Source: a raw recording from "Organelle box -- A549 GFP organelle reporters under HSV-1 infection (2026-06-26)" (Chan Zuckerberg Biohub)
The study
Live A549 human lung adenocarcinoma cells, each well carrying one GFP-tagged organelle marker, are left uninfected or infected with mCherry-tagged herpes simplex virus 1 at MOI 3, and imaged on a spinning-disk confocal every 3 h.

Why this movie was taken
It is one of 9 uninfected control fields for this marker, alongside 32 infected fields, and was not chosen for what it shows. Four panels show one field. Top left: GFP-tagged NPM1, a nucleolus marker (maximum projection, which may not span the cells' whole depth). Top right: label-free phase, one plane, reconstructed from brightfield. Bottom left: the viral mCherry channel, one plane; no virus was added to this well. Bottom right: Hoechst (DNA), one plane. Scale 0.352 µm per pixel. There are only 7 frames, at 0, 3, 6, 9, 12, 15 and 18 h after virus was added to the infected wells, so cells can move, divide or detach unseen between frames. Contrast is fixed; fluorescence is reduced in size with gamma 0.7, and the brightest parts can saturate. Bleaching, drift and focus are not corrected.

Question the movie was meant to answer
Without virus, how do the NPM1 signal, nuclei and cells look over 18 h, and does anything change?

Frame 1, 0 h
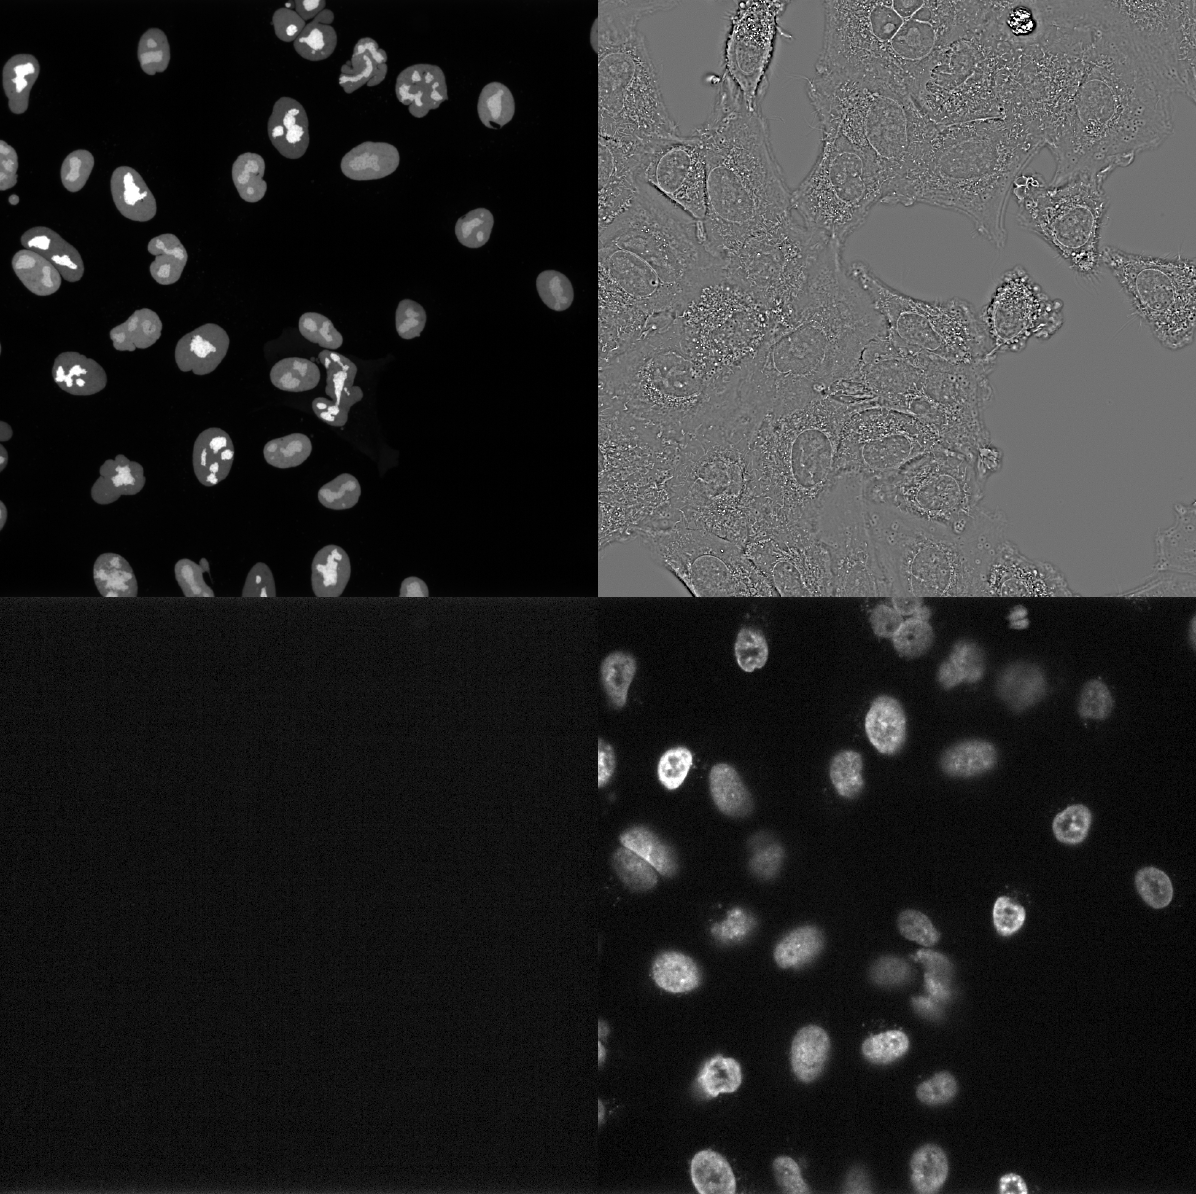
These A549 cells are running the ribosome factory that HSV-1 would disturb, but here no virus has been added. NPM1 is an abundant protein of the nucleolus's outer, granular region, where ribosomal subunits are assembled. It is known from other work to form pentamers, condense with rRNA and ribosomal proteins, and exchange continuously with the nucleoplasm, so its distribution reports on nucleolar organisation. HSV-1 is known to remodel nuclei and disperse nucleolar proteins; this well shows how much nucleoli vary and change without it.

At 0 h the cells form a spread, mostly joined layer bordering open space, and nearly all nuclei look interphase. NPM1 fills one to several irregular, often lobed nucleoli over a weaker nucleoplasmic pool, as expected of cells making ribosomes, though synthesis itself is not measured. Its brightness differs severalfold between neighbours, probably reflecting tagged-protein expression, and the brightest nucleoli may be saturated. Several nuclei are indented or lobed; one strongly misshapen nucleus belongs to a cell with faint cytoplasmic NPM1, perhaps from high expression or a past faulty division. A small, rounded, refractile body with compact Hoechst fragments is probably a dying cell, so some death predates the series. The mCherry channel shows no viral signal.

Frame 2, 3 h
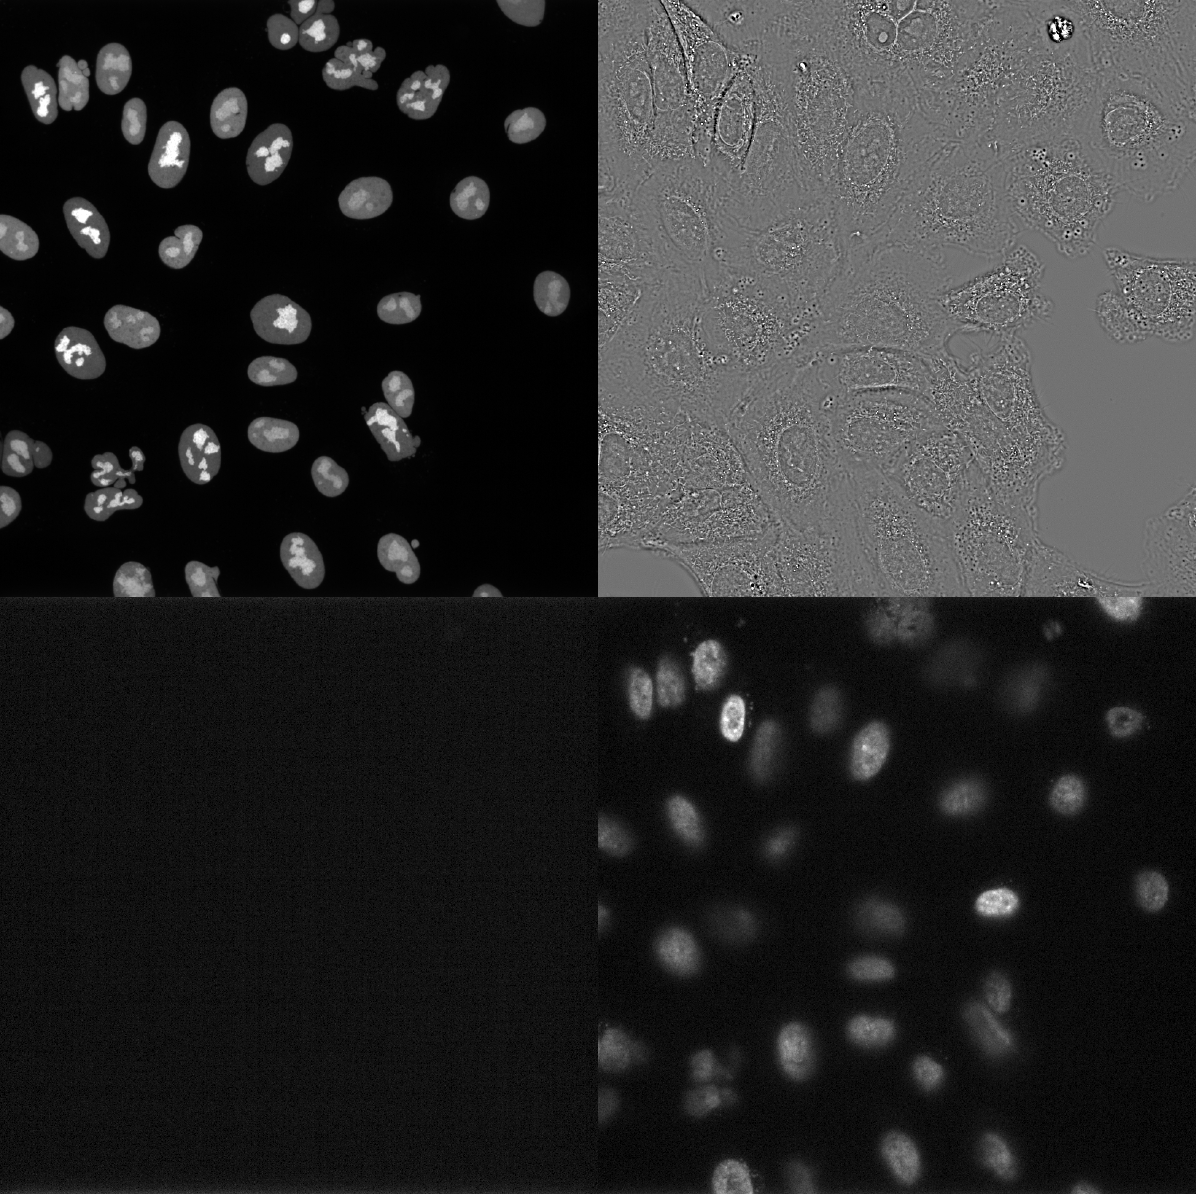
The layer is spreading and its cells are rearranging while most keep their nucleolar organisation: cells now occupy much of the bay that was open at 0 h, and nuclei that touched have separated. Recognisable nuclei keep similar NPM1 patterns, including one with about five separate nucleoli, so these condensates are stable over 3 h even if their NPM1 molecules exchange.

The misshapen nucleus that had cytoplasmic NPM1 appears more compact, with small blebs, and the cytoplasmic signal is no longer visible. If it is the same cell, high expression alone explains this poorly; nuclear re-import after a division or envelope rupture is likelier. Where one lobed nucleus lay, two irregular nuclei now sit side by side, one with a narrow, bent extension. An unseen, faulty division probably produced them, but fragmentation or arrival of another cell is possible.

No mitotic figure or viral signal is evident. Softer, dimmer Hoechst probably reflects focus or bleaching rather than DNA loss.

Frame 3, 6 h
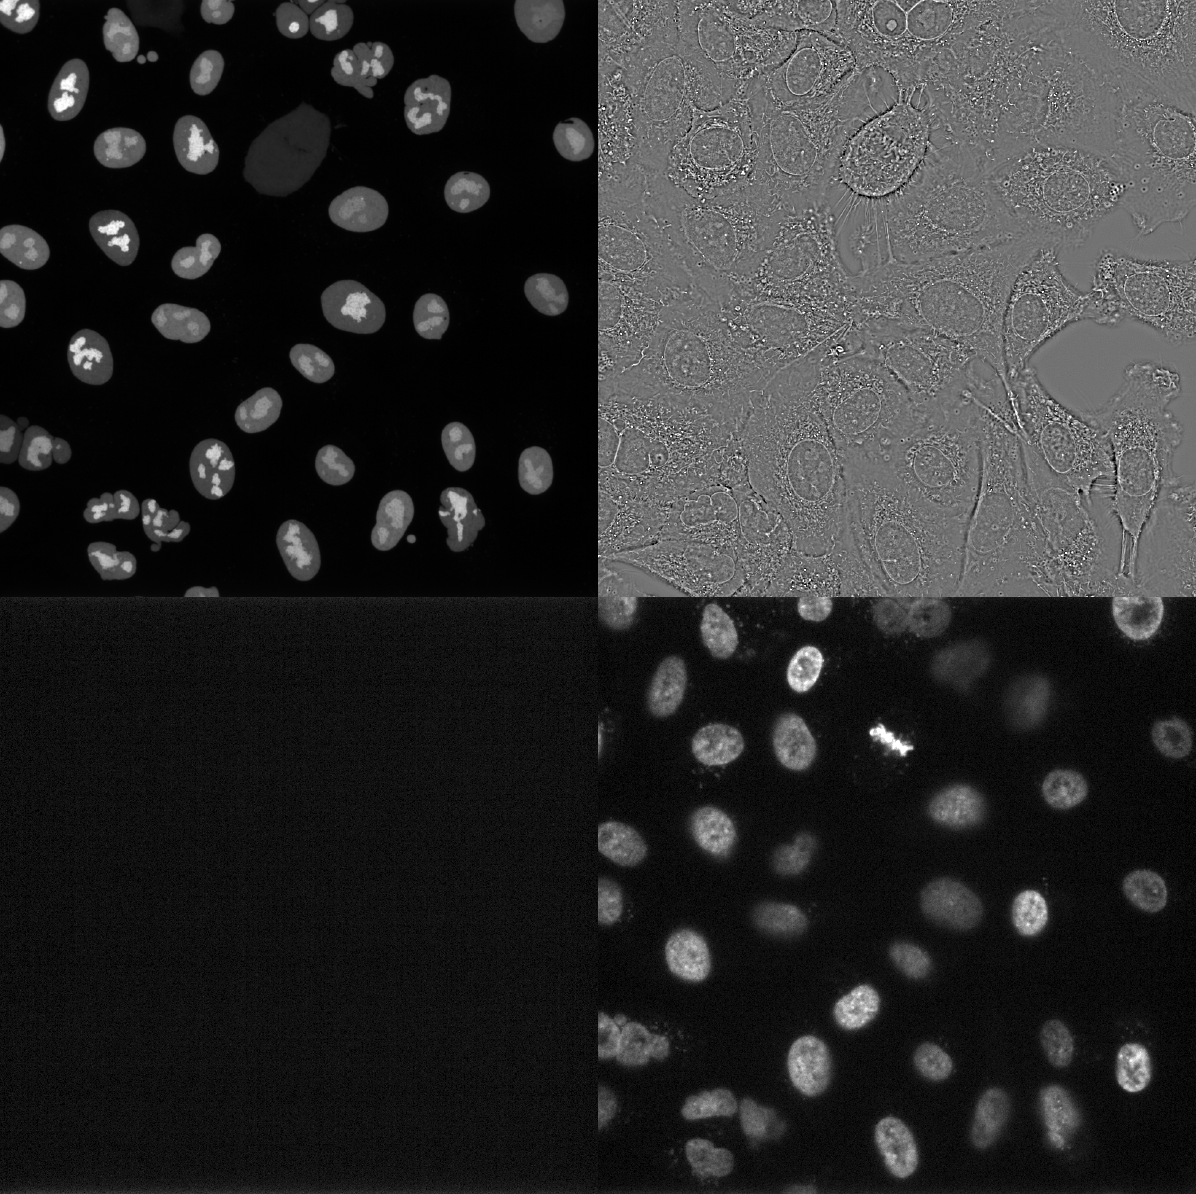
One cell has entered mitosis and dismantled its nucleoli. Its chromosomes form a tight, bright Hoechst plate, probably metaphase, while NPM1 fills the rounded cell dimly and evenly, with retraction fibres still anchoring it to neighbours. It is probably the cell that showed bright, lobed nucleoli here at 3 h. In other cells, CDK1 shuts off rRNA synthesis and phosphorylates NPM1, and envelope breakdown lets it spread, so the dimness probably reflects dilution more than loss. Diffuse NPM1 alone therefore need not mean infection. A similar faint patch at the upper edge may be a second mitotic cell, but its chromosomes are not visible.

Interphase neighbours keep recognisable nucleoli, including the five-part set. Migrating cells have joined across the bay's mouth, leaving a smaller gap. Three irregular nuclei now occupy the earlier pair's site. Each carries about as much NPM1 as each of the earlier two, and a nucleus that lay just beyond them at the field's edge is gone, so arrival of that neighbour is likelier than fragmentation. Sharper Hoechst favours focus over bleaching as the cause of the earlier softness. Viral signal remains absent.

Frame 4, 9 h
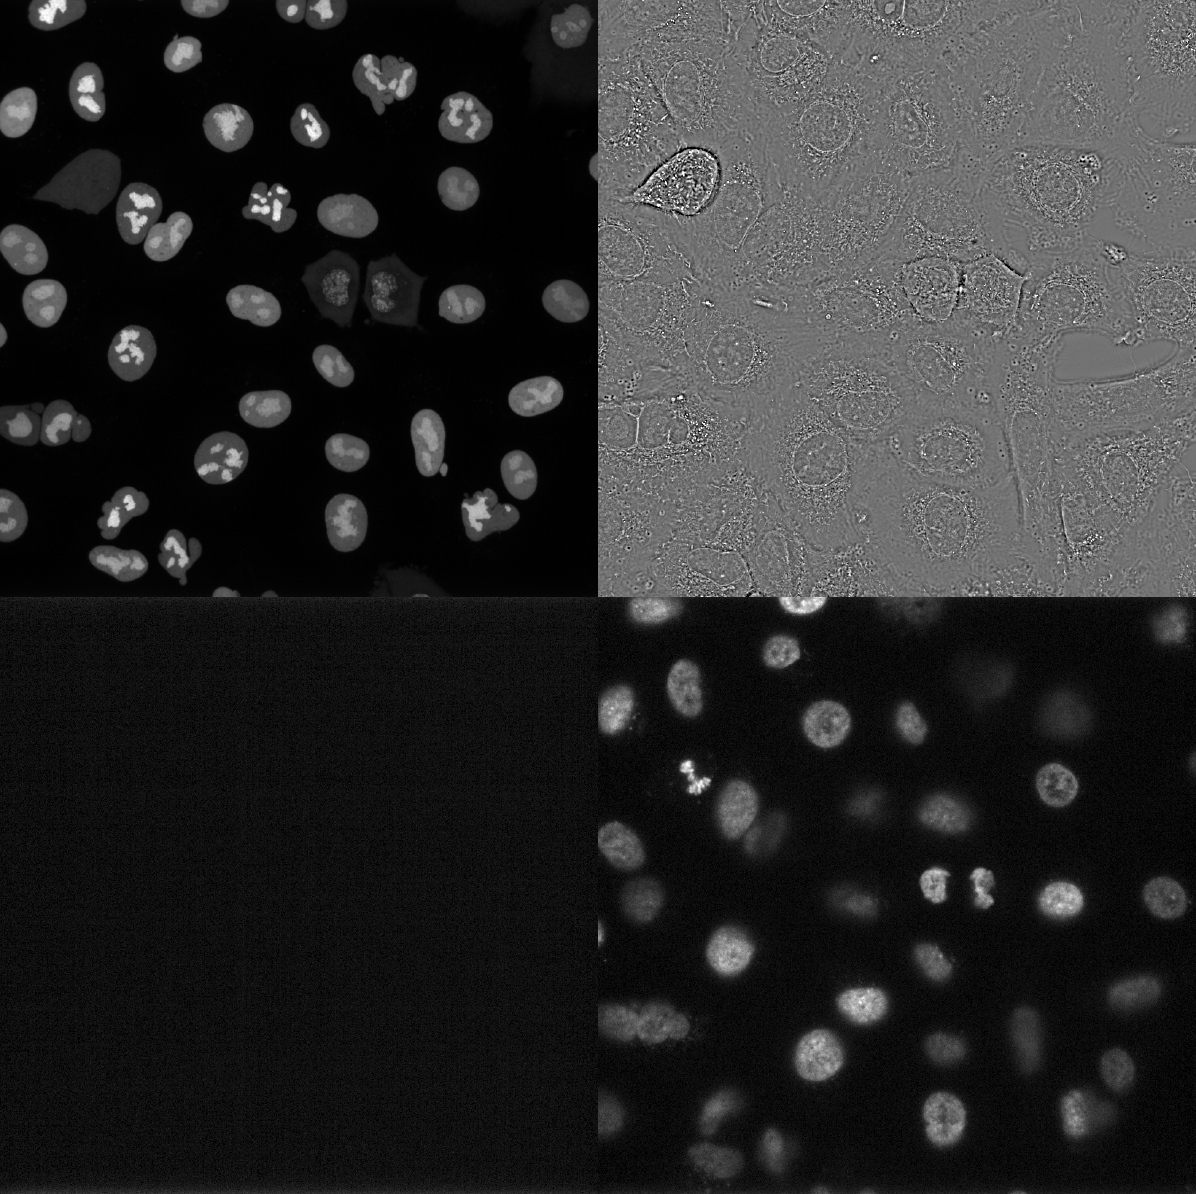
Nucleoli are now being rebuilt as well as dismantled. Two adjoining daughter cells, where a nucleus with one large nucleolus lay at 6 h, have compact, irregular Hoechst masses and a sharp new boundary between them. NPM1 forms many fine foci over the DNA but also remains in both cytoplasms, fitting late telophase or very early G1. In other cells, falling CDK1 activity and phosphatases let processing factors gather in prenucleolar bodies, which feed nucleoli as rRNA synthesis resumes and nuclear import recovers; that is probably under way here. At the upper edge, a large, weakly patterned nucleus of 6 h has been replaced by a smaller one with nucleoli and cytoplasmic NPM1, probably another new daughter with its sister out of view.

Another rounded cell has diffuse NPM1 and bright, unevenly arranged chromosomes, perhaps prometaphase or faulty alignment. The 6 h metaphase cell has left mitosis or moved: a small oval and a multilobed nucleus nearby, both with bright nucleoli, may be its daughters, but identities are uncertain.

Interphase neighbours keep large nucleoli, cells have narrowed the gap further, and viral signal remains absent. So NPM1 reorganisation here tracks division.

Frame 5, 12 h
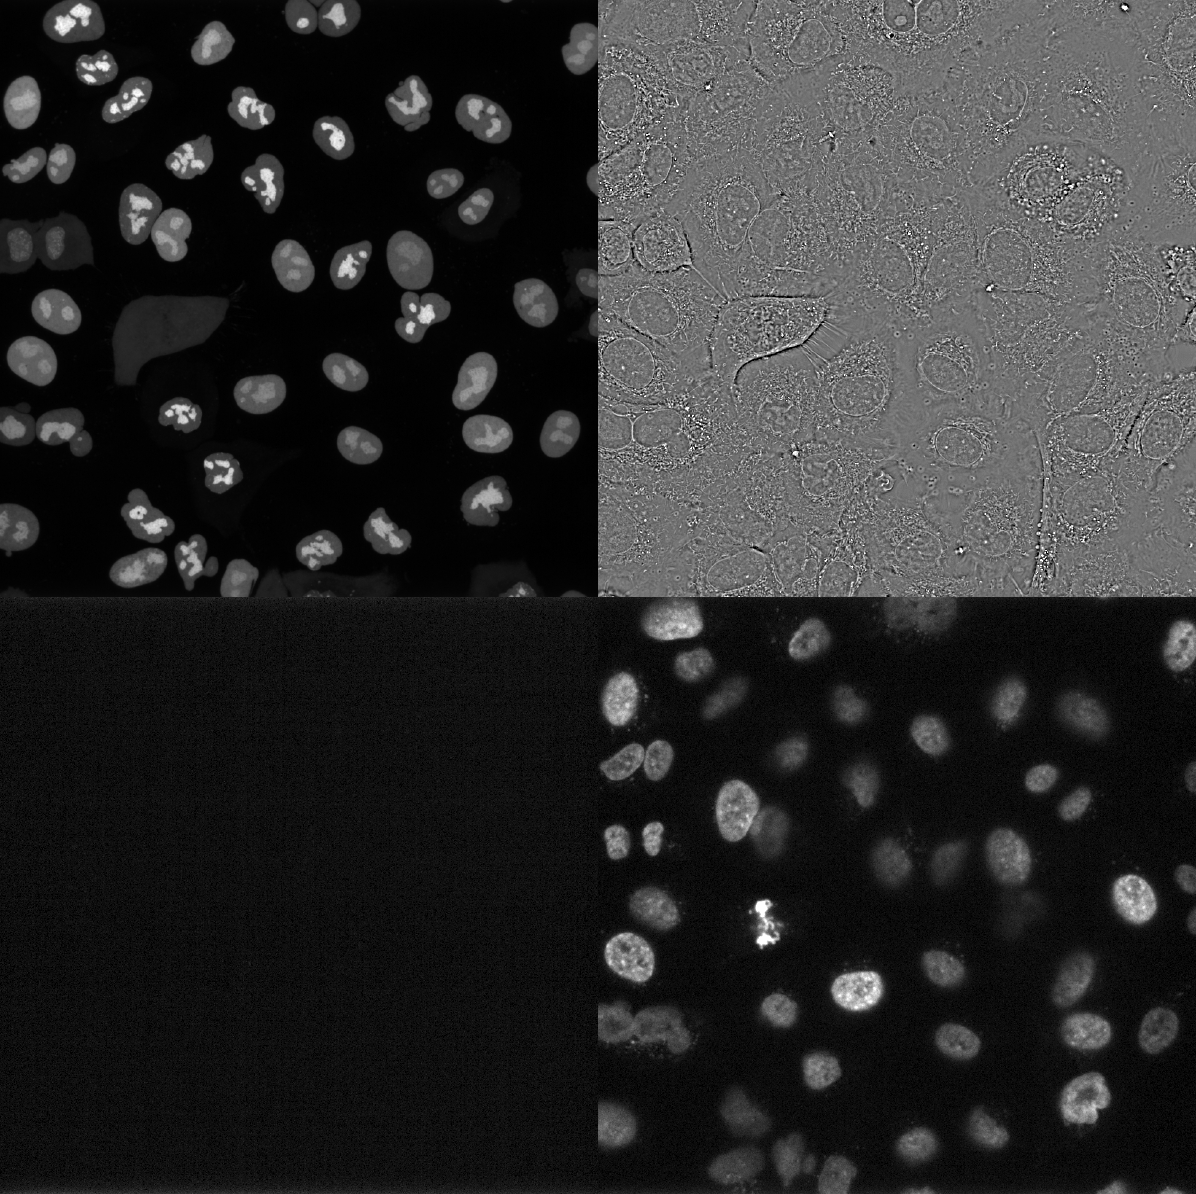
Division has become the main cause of nucleolar change in this layer, with cells at several stages at once. The rounded cell with uneven chromosomes at 9 h has probably divided successfully: two small nuclei with distinct nucleoli lie nearby, favouring prometaphase over a lasting alignment fault. Just beside them, another pair of daughters still has granular nuclear NPM1 and a cytoplasmic pool, so nucleolar rebuilding and nuclear import are incomplete.

The nucleus that held about five nucleoli has been replaced by two small ones with bright nucleoli, and so has a bright nucleus nearer the upper edge; faint cytoplasmic NPM1 in both pairs supports recent division. Dismantling and rebuilding therefore probably fit within 3 h, even though interphase nucleoli persist much longer. The heavily granular cell also now contains two small nuclei, so its vesicles did not prevent division. At the field's edge beside the bay, two more nuclei share cytoplasmic NPM1 in blebbing cells, probably daughters whose cortex has not yet settled.

A new mitotic cell has diffuse NPM1, irregularly arranged chromosomes and retraction fibres; an alignment fault is only possible. Cells have almost closed the bay, and viral signal remains absent.

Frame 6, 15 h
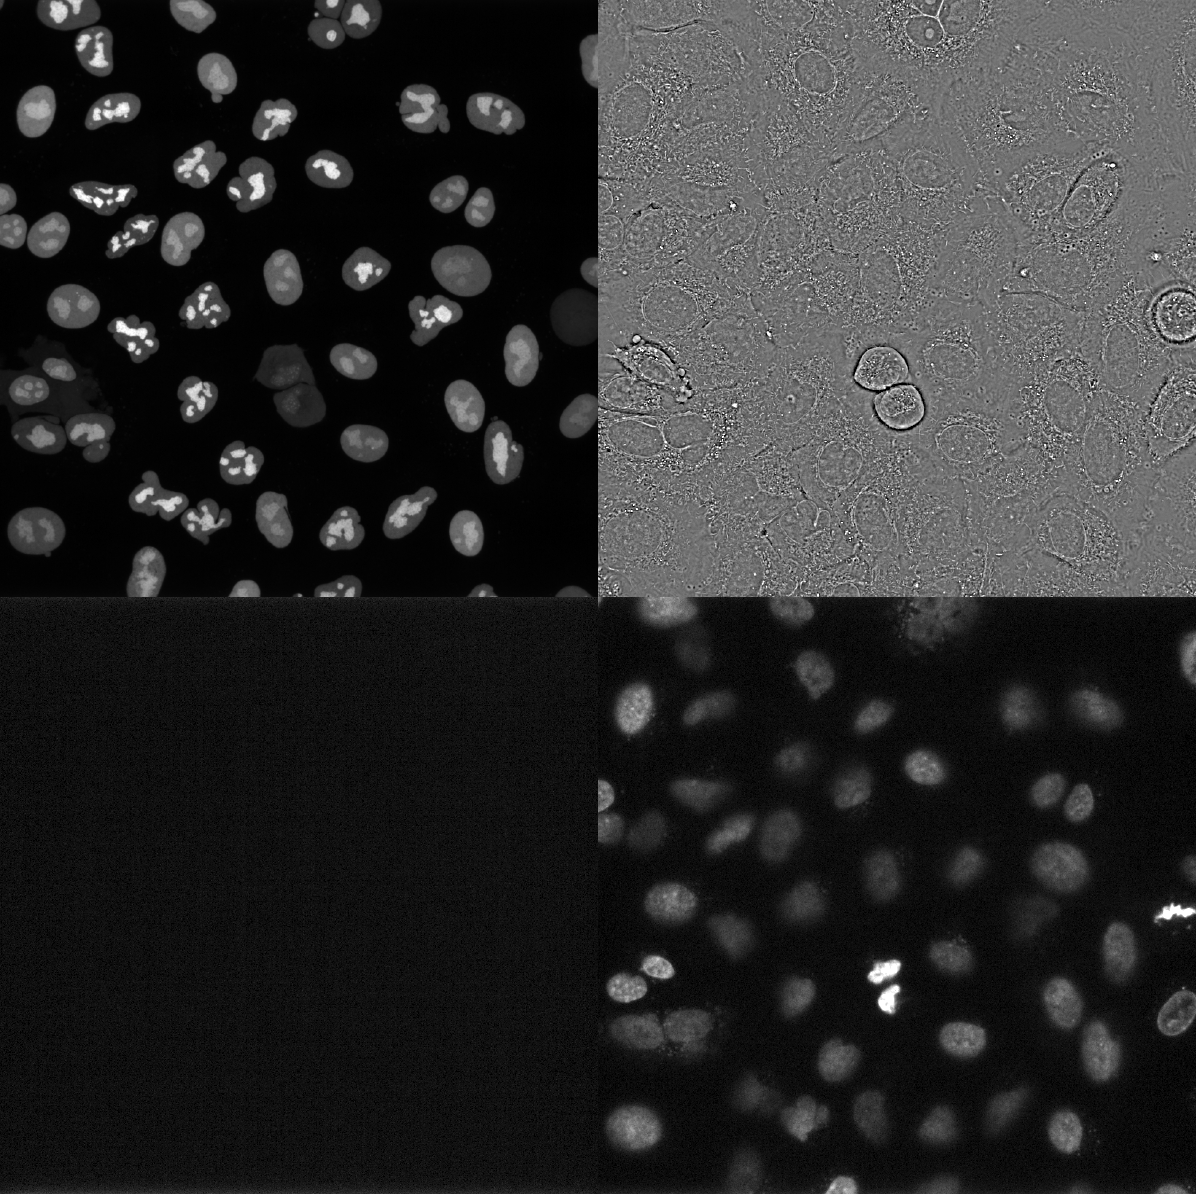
Daughter cells are finishing the return of NPM1 to their nuclei while new cells enter division. The two daughters of the nucleus that held about five nucleoli still show bright, separate nucleoli, but their faint cytoplasmic NPM1 is gone. The paired nuclei in the formerly granular cell have lost it too, so recovered nuclear import can probably clear the pool within about 3 h.

The irregular mitotic cell of 12 h is gone. Two lobed nuclei with several bright nucleoli flank its site and are probably its daughters, so any alignment fault did not block exit, though uneven segregation remains possible. A bright oval nucleus that pressed against a dimmer, notched one at 12 h has likewise given way to two irregular nuclei with bright nucleoli and little cytoplasmic NPM1, so a whole division probably passed unseen within 3 h. Elsewhere, a nucleus with strong Hoechst at 12 h has been replaced by two rounded, pinched-apart cells with compact chromosomes. NPM1 is mostly cytoplasmic, with faint granules over the DNA, fitting telophase before nucleolar rebuilding.

Another daughter pair is further along, with nucleoli formed but cytoplasmic NPM1 lingering and the cell margin still blebbing. At the field's edge a rounded cell holds a probable metaphase plate. Most interphase nucleoli persist, and viral signal remains absent.

